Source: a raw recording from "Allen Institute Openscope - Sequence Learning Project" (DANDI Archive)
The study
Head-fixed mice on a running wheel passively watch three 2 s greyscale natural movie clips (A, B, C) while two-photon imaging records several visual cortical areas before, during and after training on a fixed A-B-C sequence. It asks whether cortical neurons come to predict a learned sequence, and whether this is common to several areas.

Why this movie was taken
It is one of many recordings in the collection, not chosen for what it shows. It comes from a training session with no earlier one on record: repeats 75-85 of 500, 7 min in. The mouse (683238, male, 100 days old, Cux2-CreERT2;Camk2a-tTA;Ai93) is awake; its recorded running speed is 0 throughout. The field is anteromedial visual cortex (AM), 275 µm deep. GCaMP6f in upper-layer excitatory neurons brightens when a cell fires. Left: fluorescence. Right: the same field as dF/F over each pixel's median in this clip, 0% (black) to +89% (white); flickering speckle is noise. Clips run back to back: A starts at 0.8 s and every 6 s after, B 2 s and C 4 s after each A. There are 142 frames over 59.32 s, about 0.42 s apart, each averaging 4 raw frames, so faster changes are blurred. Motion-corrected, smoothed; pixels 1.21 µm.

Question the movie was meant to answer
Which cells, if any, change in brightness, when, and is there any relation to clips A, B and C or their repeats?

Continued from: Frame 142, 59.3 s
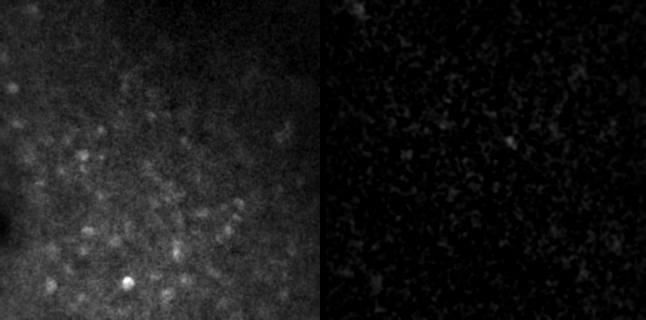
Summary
Upper-layer excitatory neurons in AM fire sparsely. Each burst brings calcium into the soma, where GCaMP6f reports it and then decays over about a second. Through ten repeats with the mouse still, small, changing groups of cells were active while most stayed near their medians. The brightest raw neuron burst at 2.9 s and filled its dendrites; by 3.4 s the branches had mostly cleared while the soma still saturated. Other strong events followed in the lower right (4.2 s), lower left (9.3 s), in the upper cluster neuron (17.2 s), lower right (23.6 s), in a lower-field cell (26.5 s), in one right-sided cell twice (40.0 and 53.0 s) and in the lower right (55.1 s). The three lower-right bursts came from three different neurons. Backpropagating spikes probably loaded the dendrites. Between events the population nearly fell silent, for example at 7.2-7.6, 15.1, 25.2 and 59.3 s, with no consistent clip phase. No field-wide surge appeared; diffuse signal rose by at most about 5%.

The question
Yes, there is a relation to the clips, carried by a minority of cells with modest, unreliable responses. The clearest is a right-of-centre neuron that rose above 20% in seven of ten As (2.1, 8.0, 14.3, 20.2, 32.0, 44.2 and, weakly, 56.0 s), 1.0 to 1.6 s after A began and at no other clip moment. An upper-left-edge source fired late in six of ten Bs, an upper-field neuron about 1 s into several Bs and sometimes early in A, and a cluster neuron late in C (0.4, 18.1, 36.2 s). Aligned to the 6 s sequence, about a quarter of 100 active sources repeated better than chance, against 1 to 7 when aligned to wrong periods, and the clip could be read from the population in 69% of moments against 33% by chance. The strongest bursts mostly were not locked. The right-edge cell fired 0.5 to 0.6 s into two successive Cs (29.4, 35.3 s) and then stopped; the right-sided cell fired in three successive Bs (40.0, 45.9, 52.2-53.0 s) but not at 58.5 s. Because the order never changes here, timing cannot separate responses to the images from prediction, and learning is not tested.

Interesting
1. The clip-locked cells skip repeats. Images could set when a cell may fire while arousal, eye position or excitability sets whether it does. Locking is fairly certain, the reason for the failures is not. Image drive is supported by a random-order session in the same mouse the day before: at the matching position, the upper-field neuron responded in every full A and B presentation and in no C or grey one. Movie tuning in mouse V1 and AM-PM is also widespread and survives scrambling of image order [PMC10619982], and in V1 variable sparse responses still represent natural images reliably [PMC7018721]. Averaging all 500 repeats against pupil and eye position, then omitting or swapping a clip, would separate drive, state and prediction.

2. Dendritic calcium repeatedly cleared before somatic calcium (2.9-3.4, 40.0-40.4, 53.0-53.4 s). Faster extrusion in thin branches could explain this, though weak dendritic signals also reach noise sooner and somata saturate the scale. The order is fairly certain; the cause is not. Fast, unsaturated imaging of soma and branches, fitting decay constants, would test it.

3. Close neighbours fired at different times, notably two right-sided cells about 15 µm apart, where activity passed from the upper (38.7 s) to the lower (40.0 s); a third cell a similar distance on had burst alone at 4.2 s. This could reflect different inputs, local inhibition or chance. The handover is clear, but interaction is speculative. Pairwise correlations over all 500 repeats, then single-cell optogenetic stimulation, would test it.

